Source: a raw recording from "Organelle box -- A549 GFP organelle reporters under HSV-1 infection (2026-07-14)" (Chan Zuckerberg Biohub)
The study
Live A549 human lung adenocarcinoma cells, each well carrying one GFP-tagged organelle marker, are left uninfected or given mCherry-tagged herpes simplex virus 1 (HSV-1) at MOI 3 and imaged every 3 h on a spinning-disk confocal. The collection lets organelles be compared with and without infection.

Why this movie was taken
It is one of 32 infected fields (wells C1, D1) for this marker; 16 uninfected fields (wells A1, B1) are the controls. This field is from well D1. Nobody chose it for what it shows. Top left: GFP-tagged NCLN, an endoplasmic reticulum marker, as the archive's maximum projection, which may not span the cells' whole depth. Top right: label-free phase, one plane. Bottom left: the virus's mCherry, which fills infected cells, one plane. Bottom right: Hoechst (DNA), one plane. Six frames at 0, 3, 6, 9, 12 and 15 h after virus was added; 0.351 µm per pixel. Fluorescence is reduced in size, gamma 0.7, with fixed contrast; the brightest parts can saturate. Bleaching, drift and focus are uncorrected. Cells can move, divide or detach unseen between frames.

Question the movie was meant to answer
Do the ER marker, cell shape, nuclei and viral mCherry signal change over 15 h after virus is added, and if so, when and in which cells?

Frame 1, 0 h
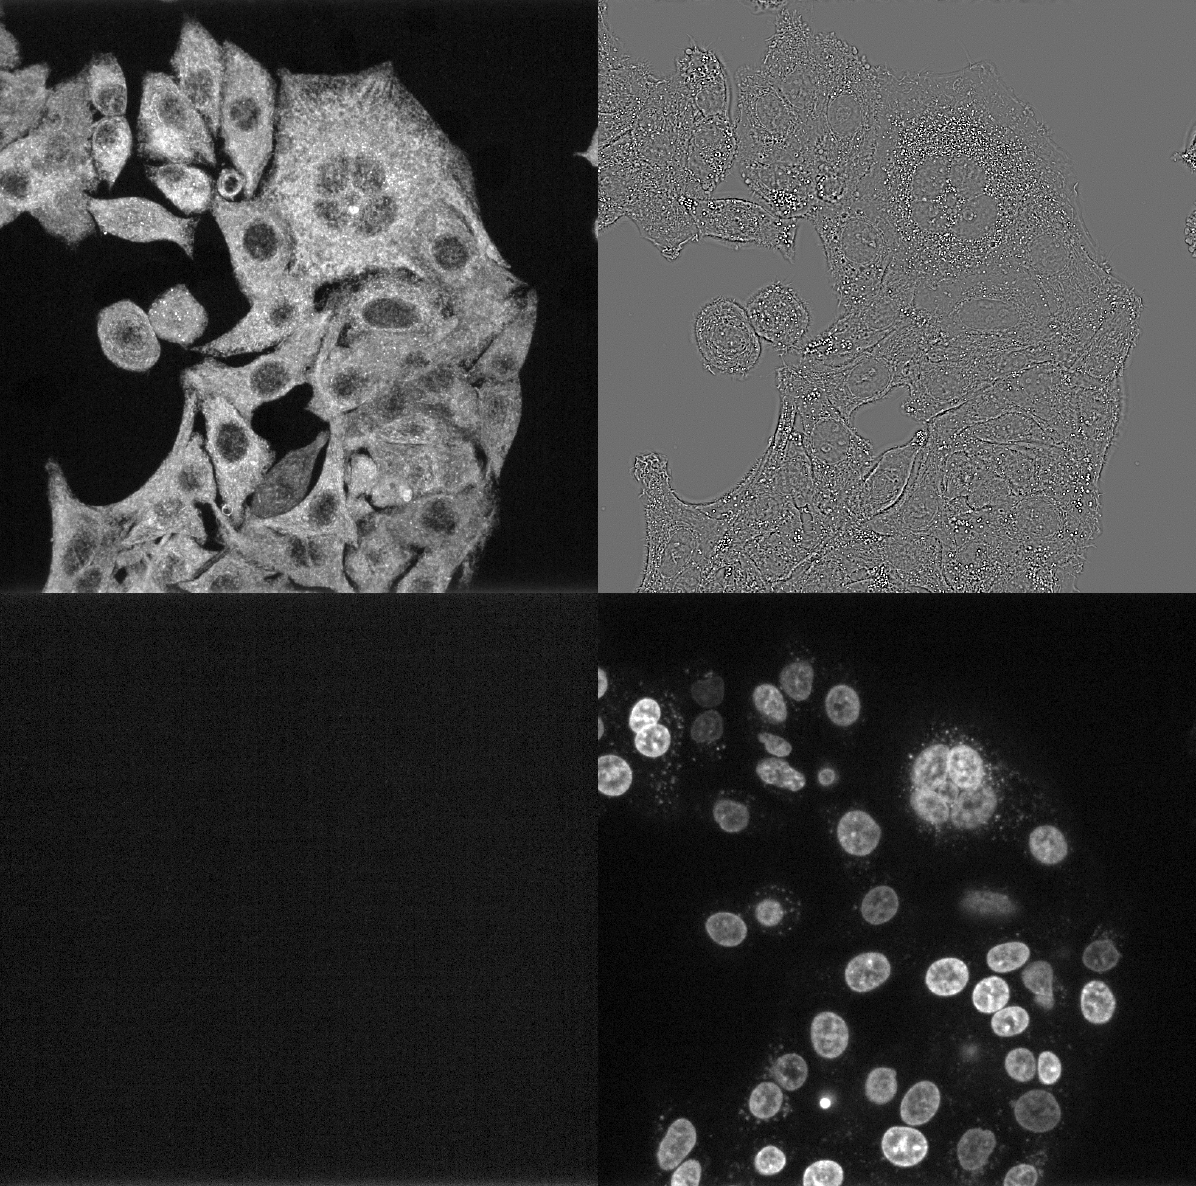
These A549 cells, an epithelial line from human lung adenocarcinoma, grow as a patchy sheet and are in their pre-expression baseline state. NCLN (nicalin) is an ER membrane protein, known from other work to belong to a translocon complex that helps insert multi-span membrane proteins. Here it marks a fine ER meshwork filling each cytoplasm out to the margins and leaving the nuclei as dark ovals. Marker level varies between cells; one spindle-shaped cell beside a gap in the sheet is clearly dimmer.

HSV-1 normally fuses with the cell, sends its capsid along microtubules to the nuclear pores and injects its DNA. The nucleus then becomes the replication site, while the ER makes viral glycoproteins. At MOI 3, about 95% of cells would receive infectious virus if delivery were random and efficient. mCherry reports viral gene expression, not entry, so its absence now is expected.

Most nuclei are smooth ovals with textured chromatin and nucleolar gaps. One giant, well-spread cell holds a cluster of nuclei or lobes; already present at 0 h, it is probably a polyploid tumour cell rather than a virus-induced syncytium. Two rounded cells lie apart from the sheet, and a small condensed nucleus suggests a dying cell, so later rounding or death cannot automatically be blamed on virus.

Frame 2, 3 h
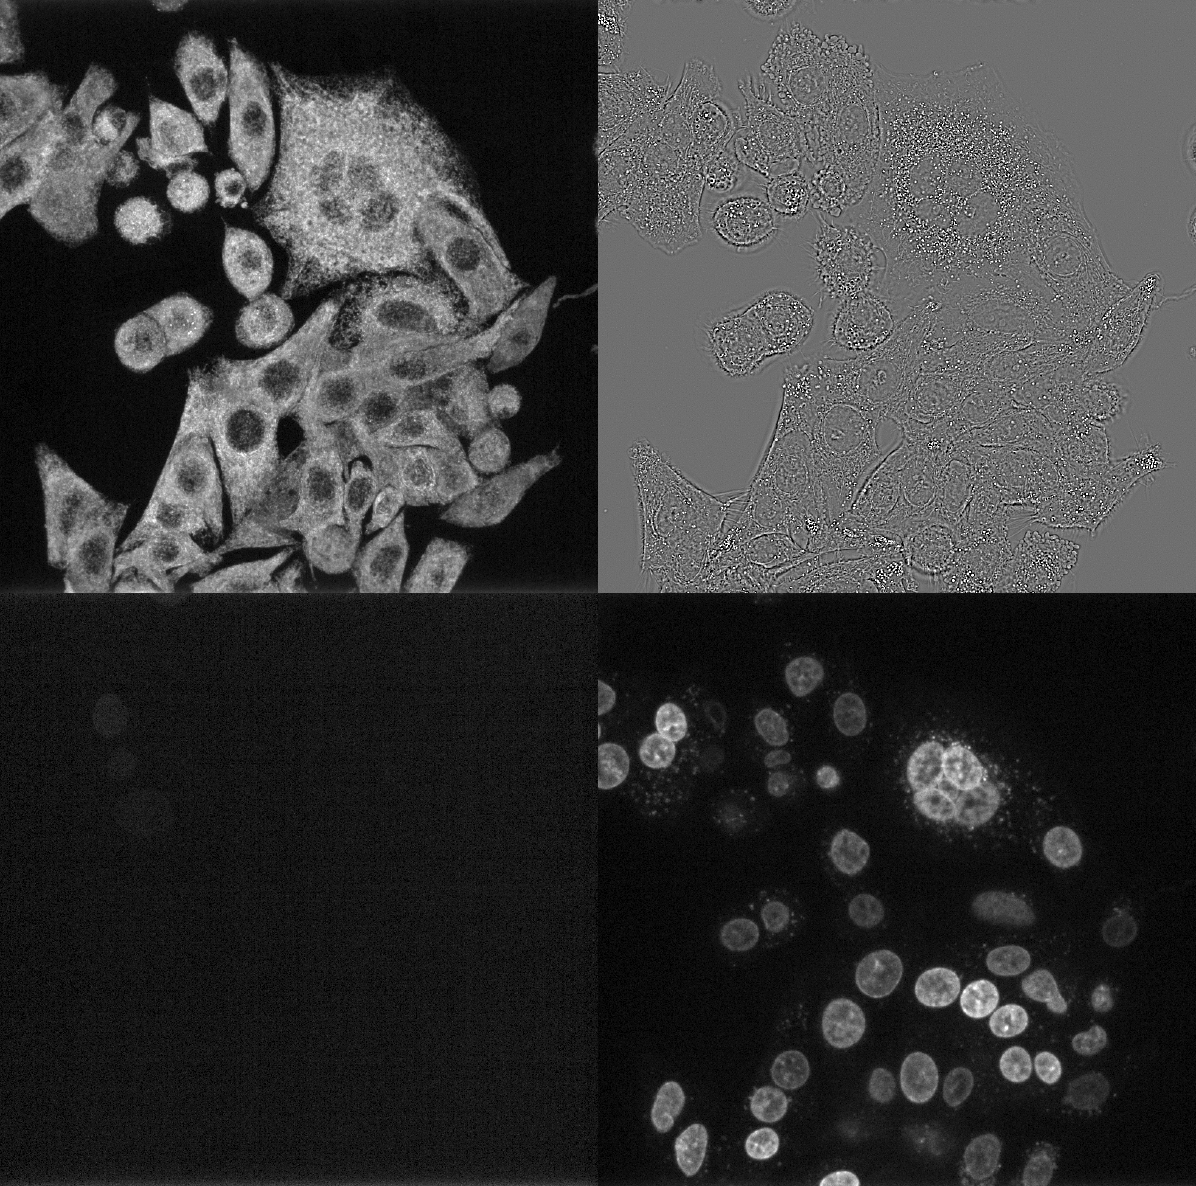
Viral gene expression has probably begun in a few cells, while the sheet is losing its flat, joined shape more widely. Faint mCherry fills three neighbouring rounded cells beside the upper gap. They probably come from the spindle-shaped cell and the stacked pair that lay there at 0 h. Autofluorescence is unlikely, because other rounded cells show no signal and uninfected fields show no cell-filling mCherry. The uppermost positive cell's dim nucleus already looks ring-like, perhaps the first chromatin displacement, though it may lie partly out of focus. Most in-focus nuclei elsewhere keep their texture.

Several mCherry-negative cells have also rounded, and gaps have opened between neighbours. Many of these cells keep a nucleus-shaped void in the NCLN signal, which argues against mitosis. Cells now cover about 53% of the field, down from 57%, whereas two uninfected fields spread by 4-5 percentage points over the same interval. The contraction therefore goes with adding virus, although an effect of the inoculum itself is not excluded. In HSV-1-infected fibroblasts, rounding usually comes with late gene expression (PMC7948757), so rounding before a visible reporter is early.

The giant cell's ER has thinned at its edge while phase still shows thin lamella there, so its ER has probably drawn inward.

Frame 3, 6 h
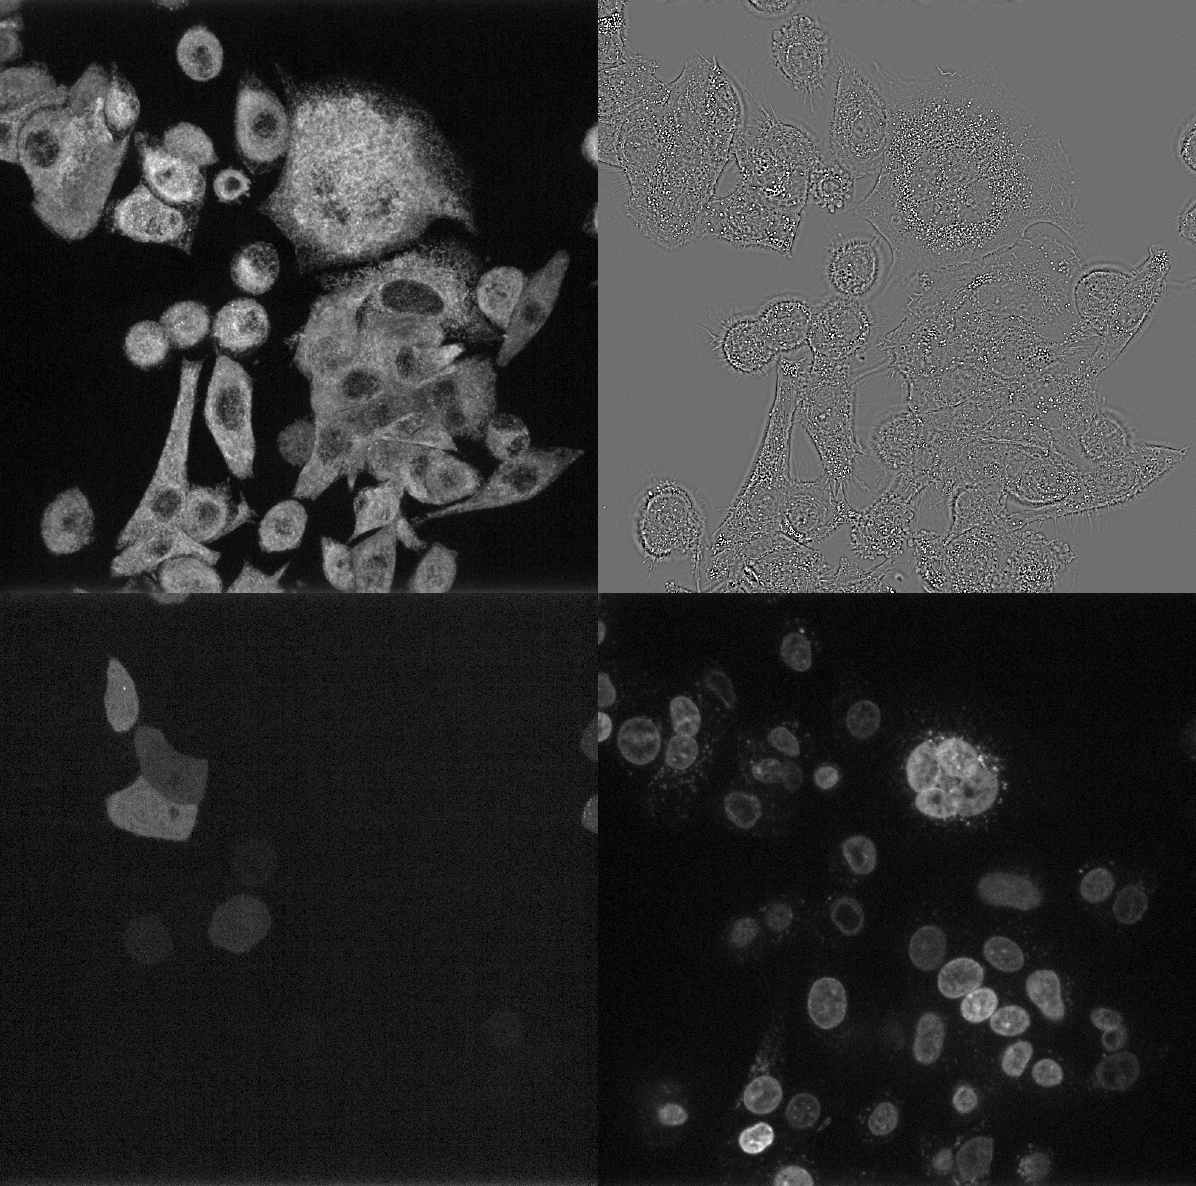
Viral gene expression is now well established beside the upper gap. The upper and lower of the first three mCherry cells are much brighter; the middle positive cell is dimmer and could be the third or a neighbour that has just switched on. The upper cell has lengthened and the lowest has flattened into a polygon, so early rounding here was reversible, not death. In the lowest, NCLN stays concentrated around the nucleus while mCherry reaches the margins, suggesting that dense ER has not followed the respreading edge.

Several cells already contracted but mCherry-negative at 3 h now glow faintly: three in the central gap and a rounded one in the lower right. In these cells the shape change preceded detectable reporter, fitting early infection but not proving it. Two cells cut by the field's edge are clearly positive. In two faint cells NCLN is packed toward one side. At least three positive cells, the upper and lowest of the first group and a central rounded one, now have a Hoechst rim and a dimmer centre, as expected if viral replication compartments are displacing host chromatin.

The lower sheet has broken into contracted, narrow cells, mostly without mCherry. Cells now cover about 44% of the field, whereas uninfected fields have spread to 64-72%, so routine culture and imaging do not explain it; infection not yet visible, or the inoculum, probably does. The giant cell has drawn its ER well inward but remains mCherry-negative, its nuclear cluster intact.

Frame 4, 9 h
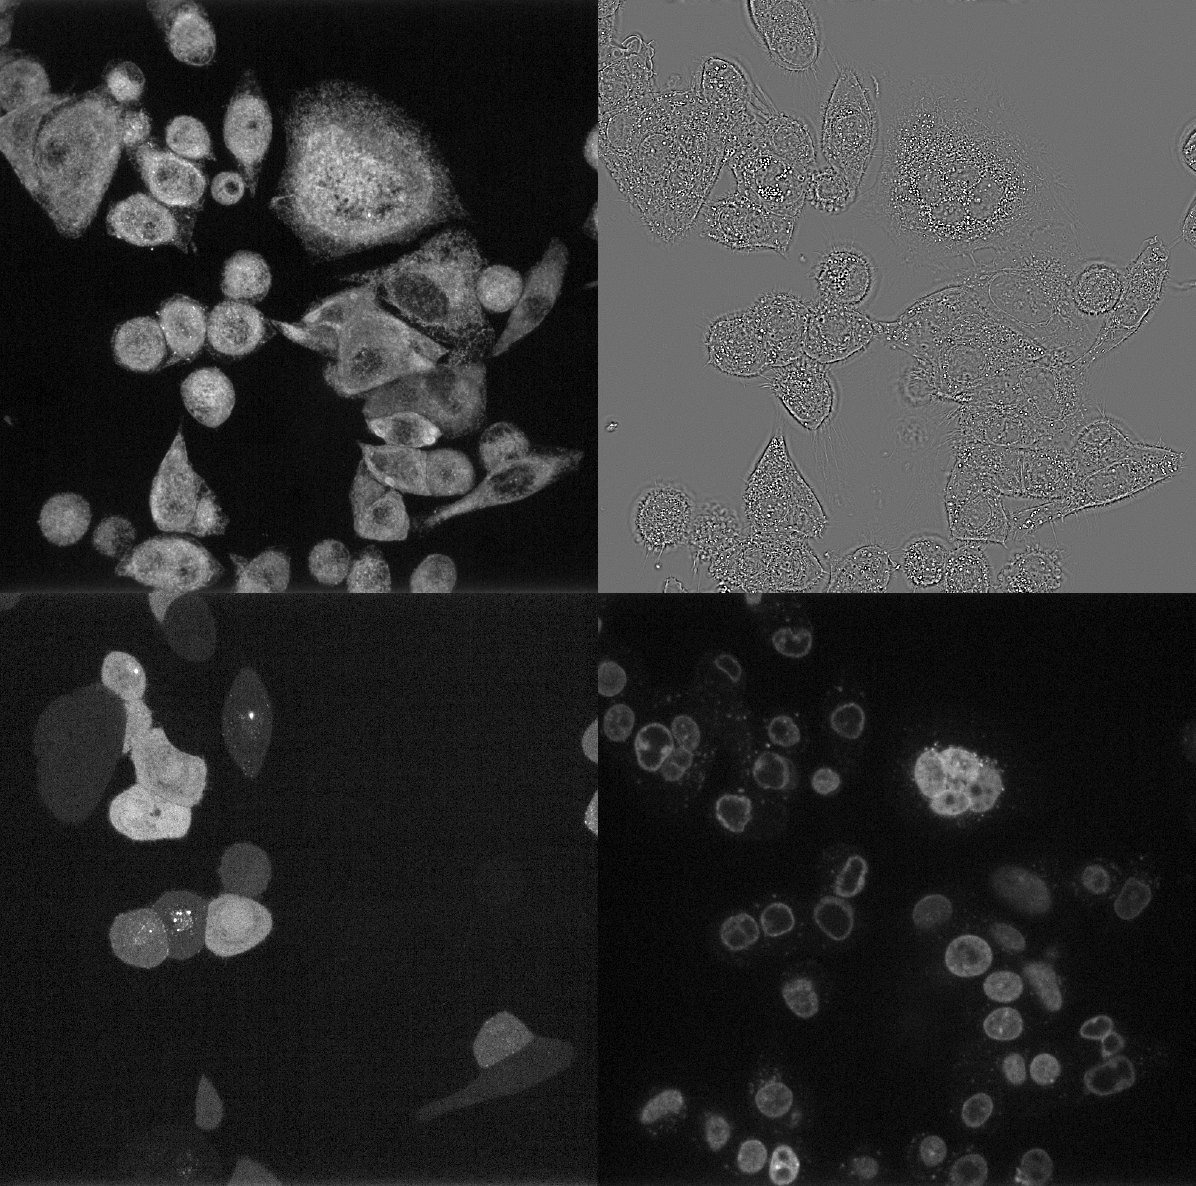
Infection has moved into nuclear remodelling, and expression is spreading through the field. The first mCherry cells and the central rounded group are much brighter. The spindle cell beside the giant cell, a large upper sheet cell, a top-edge cell, three cells at the lower-left and bottom edge and the elongated lower-right cell are newly positive; its rounded neighbour, faint at 6 h, is now bright. Such staggering is expected: even at MOI 5, onset of an HSV-1 mCherry reporter differed between cells by more than 3 h (PMC5671993). Secondary spread is also possible.

Most clearly positive cells now have nuclei with a Hoechst rim and dim interior, strengthening the replication-compartment reading: viral DNA replication probably pushes host chromatin outward, as shown directly elsewhere (PMC6832731). The large upper cell shows this while its mCherry is still faint, and a small upper-sheet cell shows a rim with no detectable mCherry, so reporter brightness does not rank infection stage. Many negative central nuclei keep their texture.

Some positive cells carry mCherry puncta, possibly lysosomal or aggregated reporter. NCLN persists, but less distinct nuclear voids in the contracted spindle cell probably reflect thickening under projection. Two lower-left elongated cells also contracted without detectable mCherry, so shape change alone does not identify an infected cell. The giant cell stays negative.

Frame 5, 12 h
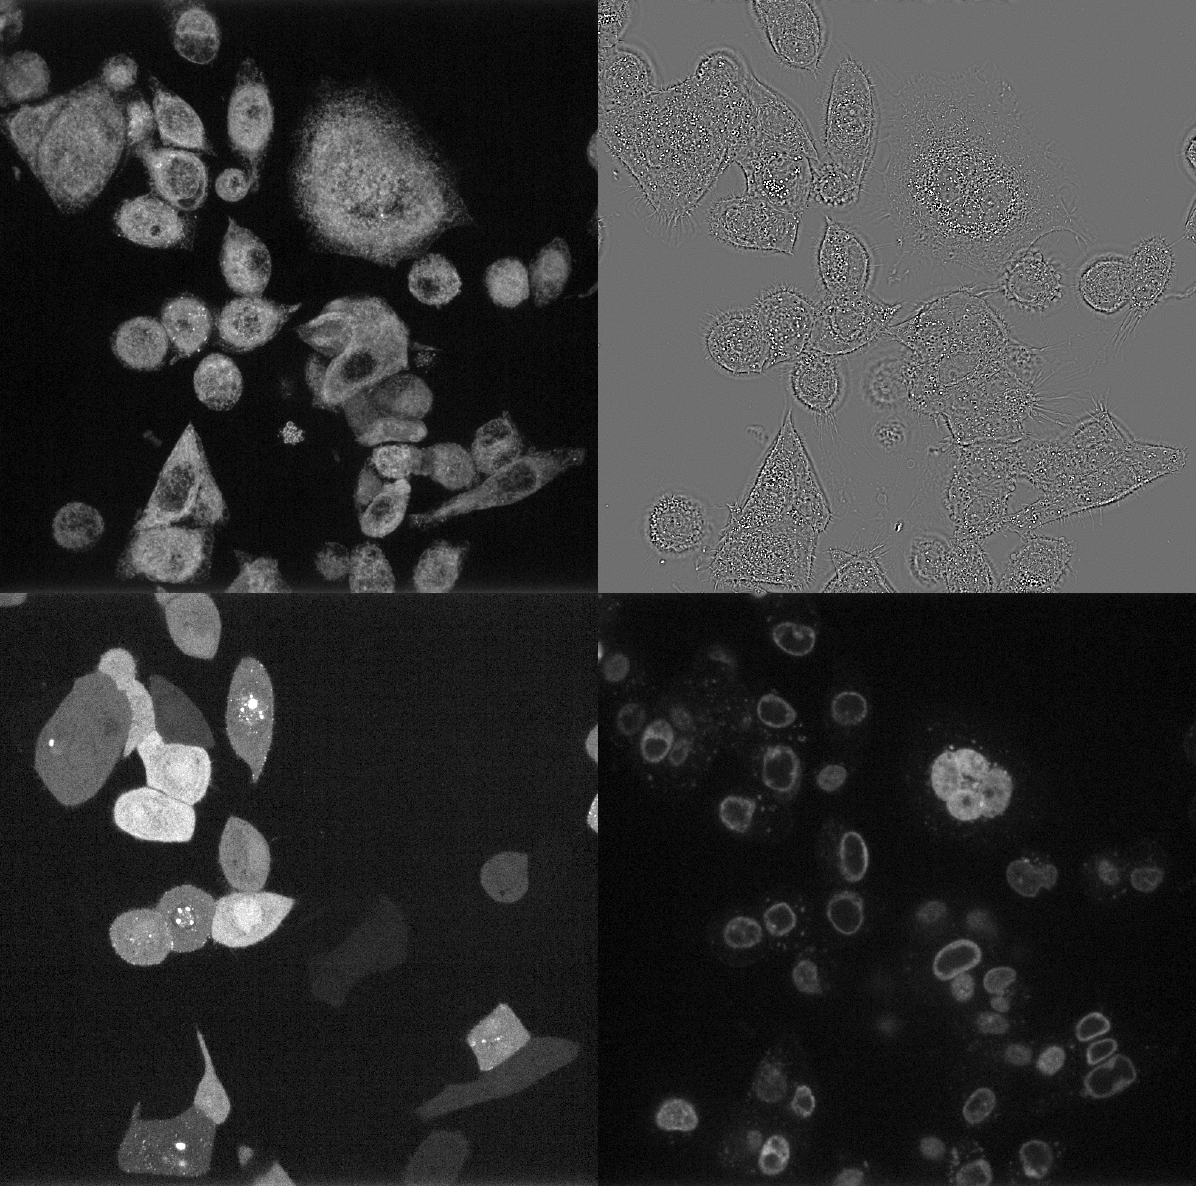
Infection is advancing within individual cells and reaching detectable expression in more of them. The early cells remain brightest, and in two of them mCherry is strongest over the nucleus, so the reporter probably enters it freely. The spindle cell beside the giant cell has gained mCherry and puncta, and the broad lower-left cell has brightened strongly, with large puncta. Newly positive cells include an upper sheet cell, a lower-right cell at the bottom edge and the broad cell of the central-right cluster; the rounded right-hand cell, barely detectable at 9 h, is now clear. The upper sheet cell already had a rim-like nucleus at 9 h, when it showed no mCherry. The broad central-right cell's nucleus has gone from textured to rim-stained while its mCherry is barely visible, again fitting nuclear remodelling that precedes strong reporter signal.

Shape changes run both ways: the uppermost central rounded cell has lengthened as it brightened, whereas the thin, spread cell below the giant cell has rounded without detectable mCherry. A tall lower-left cell, also negative, has spread and regained a clear NCLN void, supporting thickening rather than ER loss as the reason voids blur. NCLN otherwise persists in positive cells. A vesicle-like NCLN cluster in the gap is probably debris from a dying cell. The giant cell stays negative.

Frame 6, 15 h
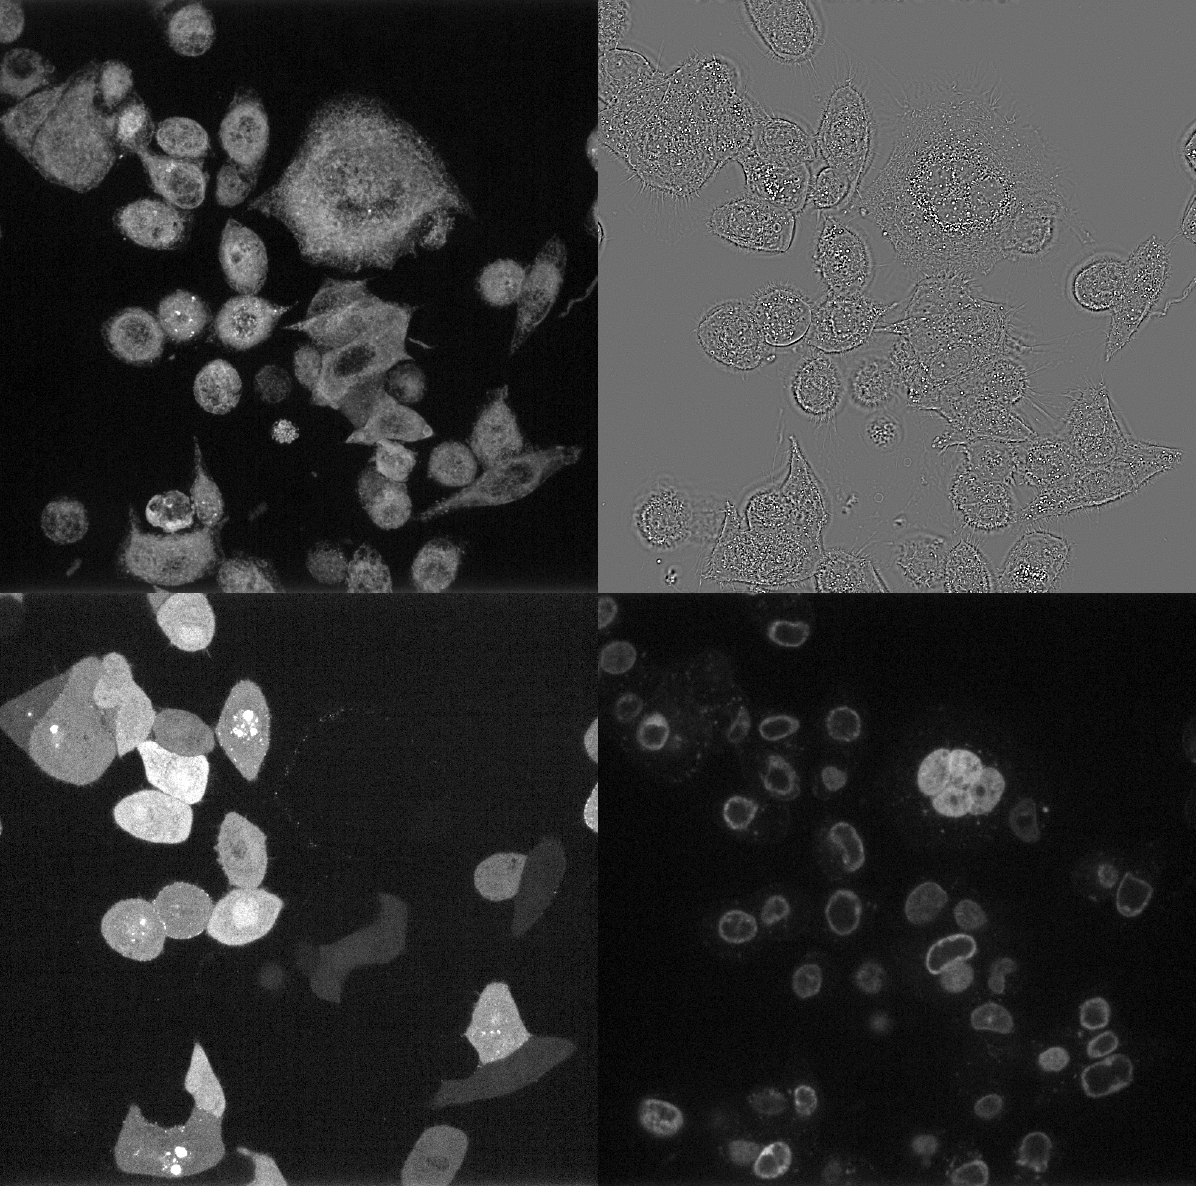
Reporter expression is still spreading at 15 h, but the most severe cell collapse occurs without it. The tall lower-left cell has shrunk into a small body with ragged, clumped NCLN around dark, vacuole-like spaces, so its recovery was brief. It is probably dying, from undetected infection or stress, while the positive cells beside it stay attached.

The elongated partner of the rounded right-hand cell has spread, gained a rim-stained nucleus and become faintly positive. A cell left of the large upper cell and a small round central cell are also clearly positive now, and an isolated rounded lower-left cell is barely so. The top-edge cell concentrates mCherry over its nucleus, more than twofold above its cytoplasm, and the spindle cell's puncta have enlarged, consistent with reporter accumulating in aggregates or lysosomes. One central rounded cell has instead lost its bright mCherry puncta from the imaged plane.

NCLN remains in positive cells; that same central cell has larger NCLN puncta, suggesting local ER clustering or turnover, not wholesale loss. The giant cell has respread its ER leftward and stays negative; faint mCherry dots along its margin may be adsorbed virus or debris. Cells now cover about a third of the field, while three uninfected fields have spread to nearly three quarters or more. Contraction across the field is therefore tied to adding virus, even though its cause in any one negative cell is not shown.

